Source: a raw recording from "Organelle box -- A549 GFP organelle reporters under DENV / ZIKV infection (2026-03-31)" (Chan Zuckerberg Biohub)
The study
Live A549 human lung adenocarcinoma cells, each well carrying one GFP-tagged organelle marker, were imaged in 3D every 6 h on a spinning-disk confocal in four conditions: two uninfected replicate wells, Dengue virus and Zika virus. The collection records organelles and label-free cell structure over time with and without infection.

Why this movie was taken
It is one uninfected control field (well B1) among 36 fields with this marker (18 uninfected, 9 Dengue, 9 Zika); nobody chose it for what it shows. Left panel: GFP-SEC61B, a marker for endoplasmic reticulum, as the archive's maximum projection, which may not span the cells' whole depth. Right panel: label-free phase of the same field, one plane, reconstructed from brightfield. Virtual-stain channels for nucleus and membrane exist in the archive but are not shown. Scale 0.352 µm per pixel. There are only 4 frames, at 0, 6, 12 and 18 h after the first, so cells can move, divide or detach unseen between them. Contrast is fixed across movies, with gamma 0.7 on GFP; the brightest parts can saturate. Bleaching, drift and focus were not corrected. No virus was added to this well.

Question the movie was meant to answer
Over 18 h without virus, what happens to the cells' number, shape and arrangement, and to the distribution and brightness of the SEC61B signal, as a baseline for the infected wells?

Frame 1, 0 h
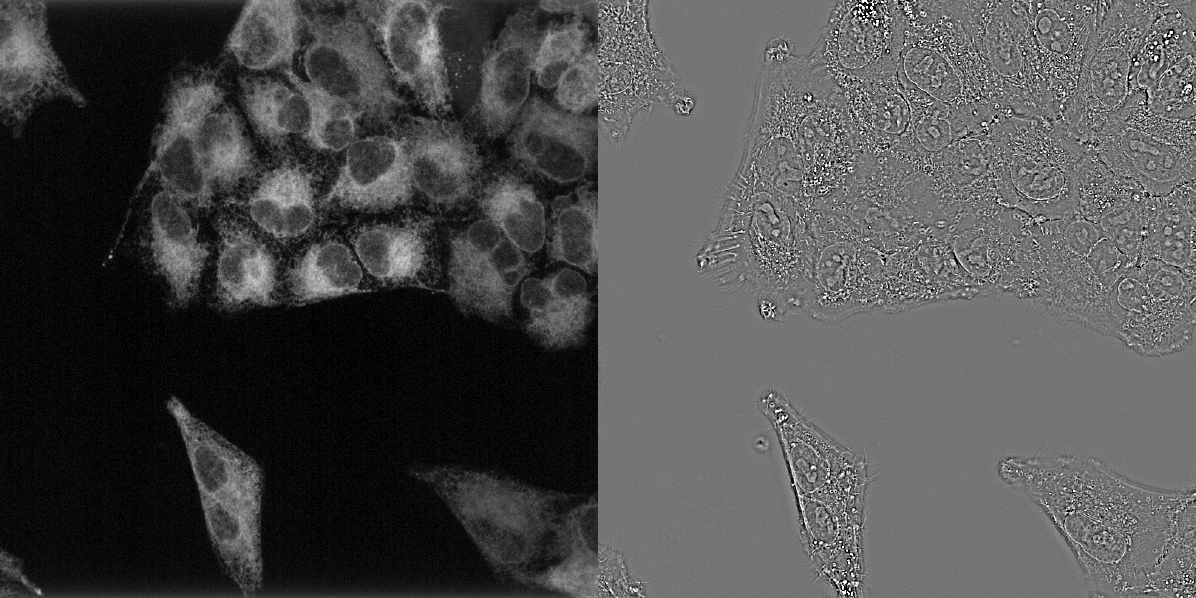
The endoplasmic reticulum (ER) in these A549 cells is continuous from the nuclear envelope out to peripheral tubules. SEC61B, a tail-anchored subunit of the translocon that feeds new secretory and membrane proteins into the ER, marks this network. Dengue and Zika viruses are known to replicate on remodelled ER membrane, gathering it beside the nucleus [PMC10754076], so this virus-free well asks how much the ER and the cell layer change through growth, movement and division alone.

At the start, the cells look healthy and spread. Most form a cohesive epithelial island of roughly two dozen cells bordering bare substrate, with a few outliers. Phase shows flat cells with nucleoli in intact nuclei, and no clearly rounded mitotic or blebbing, dying cells. SEC61B rims the nuclei, is densest beside them, often on one side, and thins into a lacy mesh at the margins. Brightness differs between neighbours, probably from unequal expression and cell thickness; one nucleated island cell shows only a faint, even haze with no network, so it probably lacks the marker. At least four island cells have nuclei with two or three lobes, or several nuclei pressed together, and the spindle-shaped outlier appears to hold two nuclei, perhaps from incomplete or recent division.

The island's free edges look taut. On one side a thin ER strand follows the border to a corner fringed with fine fibres, probably retraction fibres left as the margin pulled back.

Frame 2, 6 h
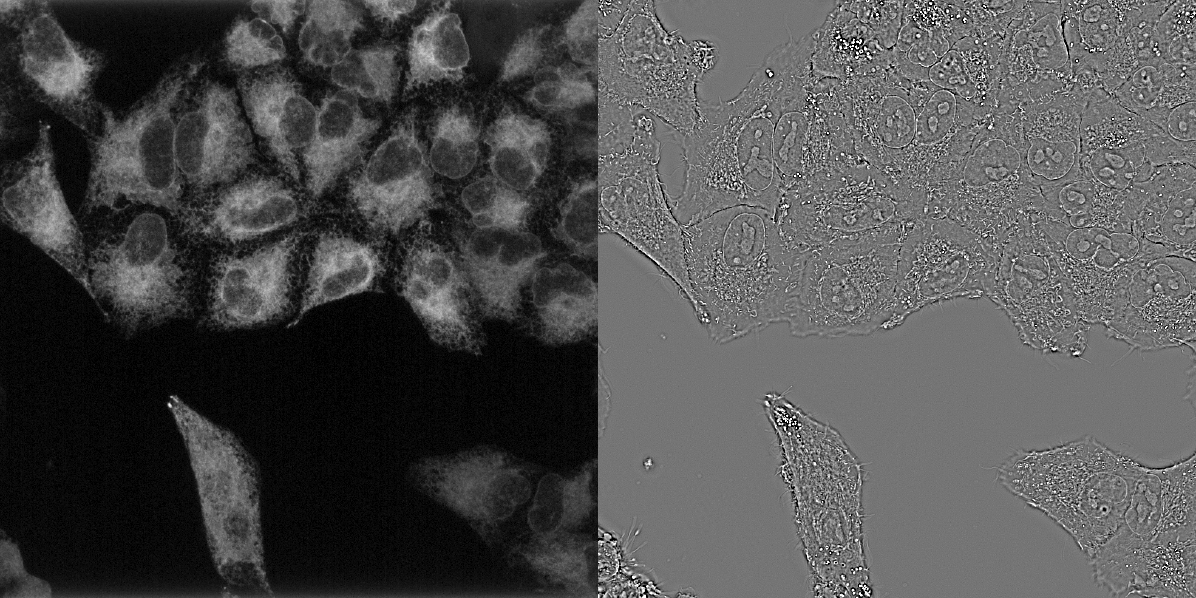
The epithelial island is rearranging and closing gaps by migration, while its ER organisation stays essentially the same. Bare substrate falls from about 47% to 35% of the field. On the island's outer flank, cells have spread over the corner that carried the presumed retraction fibres, so any retreat there did not last. A tapered cell, probably from outside the field, and the nearby outlier now touch the island, leaving a narrow notch of bare substrate. More cells are in view on this side, at least partly through immigration. No mitotic figure is evident inside the island, but at the field's corner a smooth, two-lobed, thick cell or pair is fringed with fine fibres, which fits rounding or just-completed division, though the border cuts it off.

The lower margin has moved outward unevenly, by up to roughly 10–15 µm in places and hardly at all in the concave arc, where actomyosin tension between anchored points probably works against local lamellipodial spreading. Phase shows thin cytoplasm beyond the visible SEC61B mesh, about as wide as at the start, so an ER-poor rim is a standing feature of these free edges. SEC61B still rims nuclei and is densest to one side of them, at broadly similar brightness. Several nuclei are deeply lobed, including those of two cells occupying the places of the lobed pair seen at the start, so the shape is probably not just a brief stage after mitosis. The spindle-shaped outlier has barely moved; one nucleus is clear and the other is veiled by ER, so its binucleation remains unconfirmed.

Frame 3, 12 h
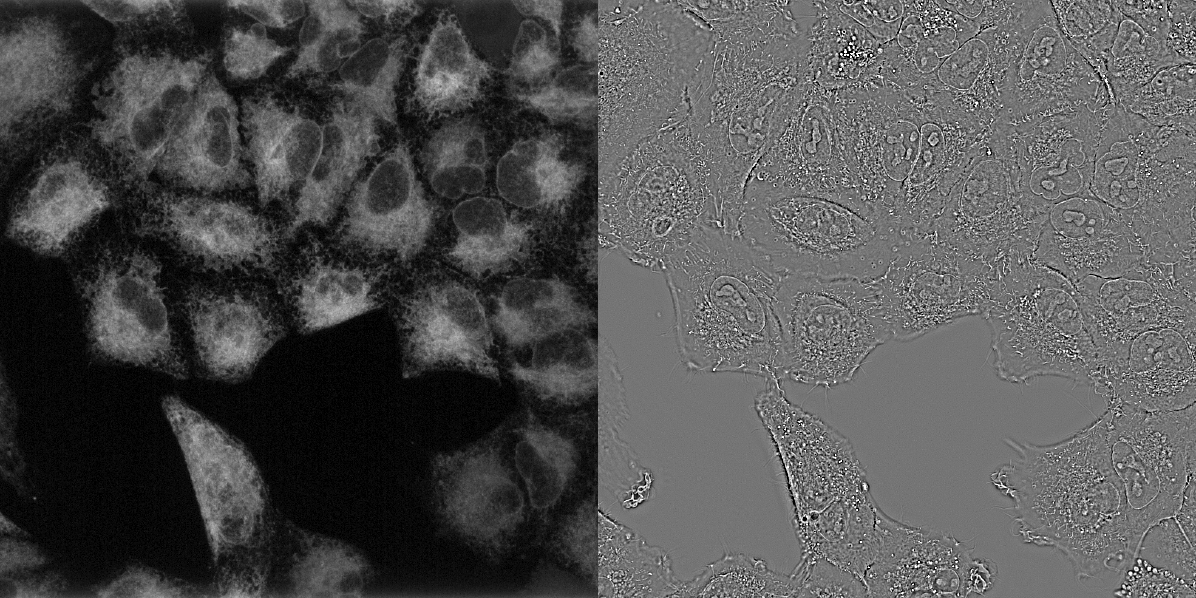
The epithelial layer is knitting together as cells spread and make new contacts, cutting bare substrate from about 35% to 19% of the field and leaving an increasingly enclosed pocket. The flank notch has closed: the tapered cell has become more compact and polygonal beside its neighbours, and a broad, dim cell, blurred as if partly out of focus, occupies the upper gap. The island's front has advanced until one cell meets the tip of the spindle-shaped outlier. At the outlier's other end, cells entering from below now touch its base through thin, ER-poor cytoplasm, while its ER-dense body keeps almost the same width, about 25 µm. The lower pair has joined the island on the far side. More cells border the gap from below, probably through immigration; flattened cells also lie where the rounded, fringed cell or pair stood at the corner, consistent with respreading after division, though identities are uncertain. One cell keeps its smooth concave edge, fitting a tension-bearing margin.

SEC61B remains a perinuclear-dense, peripherally lacy network with broadly similar brightness. In several front cells, ER mesh now obscures the nuclear rim while phase still shows nuclei, so ER lying over the nucleus, or a shift in projected depth, is likelier than nuclear-envelope breakdown. Cell arrangement therefore changes much more than ER organisation.

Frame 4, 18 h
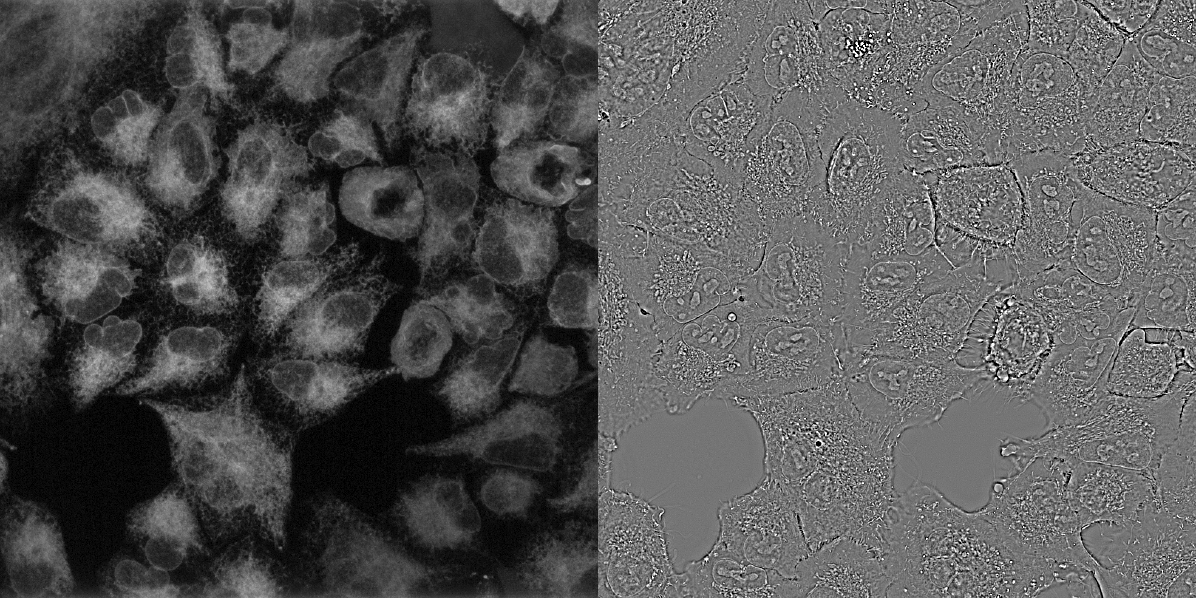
The cells have nearly completed a continuous sheet, leaving about 6% of the field bare, and probable mitoses now accompany migration. The former outlier has spread into a broad, pointed cell joined to the island, its ER-dense body now up to about 39 µm wide, splitting the bare substrate into two pockets with smooth concave borders. It shows two nuclei within one ER network, which supports its identity and a lasting binucleate state.

Two cells on the island's far side have smooth outlines, strong phase edges and peripheral SEC61B around a central dark zone without a nuclear rim, several times dimmer than interphase nuclei nearby. This fits mitosis, when the spindle sits in a zone largely free of ER, with membrane packed around it [PMC9066052]. A third rounded cell, with apparent retraction fibres, keeps a nucleus-like outline and a less empty centre, so it may be entering or leaving mitosis, or detaching.

The area first held by the island carries about as many cells as at the start, so the extra cells have filled former bare substrate rather than crowding the island. Small compact cells now sit beside very broad ones. At least ten cells have lobed or multiple nuclei sharply outlined by SEC61B, with dense ER packed to one side. Faulty segregation, nuclear deformation or, for some, recent mitotic exit could explain this. Such nuclear and ER variation therefore arises without virus, while SEC61B brightness stays broadly similar.

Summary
The ER in these uninfected A549 cells surrounds the nucleus, continues into a peripheral tubular mesh and moves with each cell as the epithelial layer spreads. At 0 h, a cohesive island of about two dozen cells faced broad bare substrate, with a few outliers and no clear mitoses. By 6 h, cells had spread past a corner that carried probable retraction fibres, neighbours had moved in, and one rounded cell or pair at the field's corner hinted at division. By 12 h, the flank notch had closed and the front had reached the spindle-shaped outlier. Concave free edges at both times fit actomyosin tension between adhesions, though neither was labelled; other epithelia close concave edges this way and convex ones by crawling [PMC12527913]. By 18 h, a nearly continuous sheet left two small pockets, and two cells probably in mitosis kept SEC61B around an ER-poor centre. Migration and spreading are therefore well supported as causes of gap closure, while division probably added cells. Most cells kept the same ER plan: nuclear rim, dense one-sided perinuclear ER and peripheral lace.

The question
The movie answers this partly. By eye, cells in view rose from about 28 at 0 h to about 47 at 18 h, but immigration and division cannot be separated across 6 h gaps. Bare substrate fell from about 47% to 35, 19 and 6% of the field. Average area per cell hardly changed (roughly 840 and 890 µm²), and the island's original footprint held about as many cells at 18 h as at 0 h, so the extra cells filled bare ground without crowding the island. SEC61B distribution stayed broadly stable, except in the rounded or probably mitotic cells. Mean signal over cell area fell by about 13%; three other uninfected fields changed by −12, −8 and +7%, so this small fall is not a consistent trend, and bleaching, focus and cell turnover could each produce it. Brightness varies far more between cells, and one cell shows no ER network at all, probably for lack of marker.

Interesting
1. Several nuclei are lobed or multiple: at least four cells at 0 h and ten at 18 h. Other uninfected fields show such nuclei too. Dense ER is often packed on one side, which matters because Zika infection is reported to form a crescent of dense ER near the nucleus [PMC7708840]; one-sided dense ER alone would not mark infection here. Faulty segregation or cytoskeletal deformation could explain the nuclei; persistence across 6 h at the same places argues against recent mitotic exit in every case. I am confident of the shapes, not the cause. DNA and lamin labels imaged every few minutes would distinguish these.

2. The spindle-shaped outlier's ER-dense body kept its width, 22–25 µm, until 12 h, when island cells met its tip and other cells its base; by 18 h it reached about 39 µm. Contact may promote spreading, but timing alone is weak evidence. Two nuclei seen at 0 and 18 h support its identity. Frequent imaging, with E-cadherin blocked or contact prevented, would test this.

3. Phase shows thin cytoplasm beyond visible SEC61B at free edges in every frame, so the ER-poor rim is not a sign of one spreading episode. It was wider at convex than concave edges, by about 1–3 µm. ER may reach closer to tension-bearing edges than to crawling ones, with low to moderate confidence because thin ER could be too dim or outside the projection. Co-imaging membrane, microtubules and a second ER marker at higher resolution would test it.

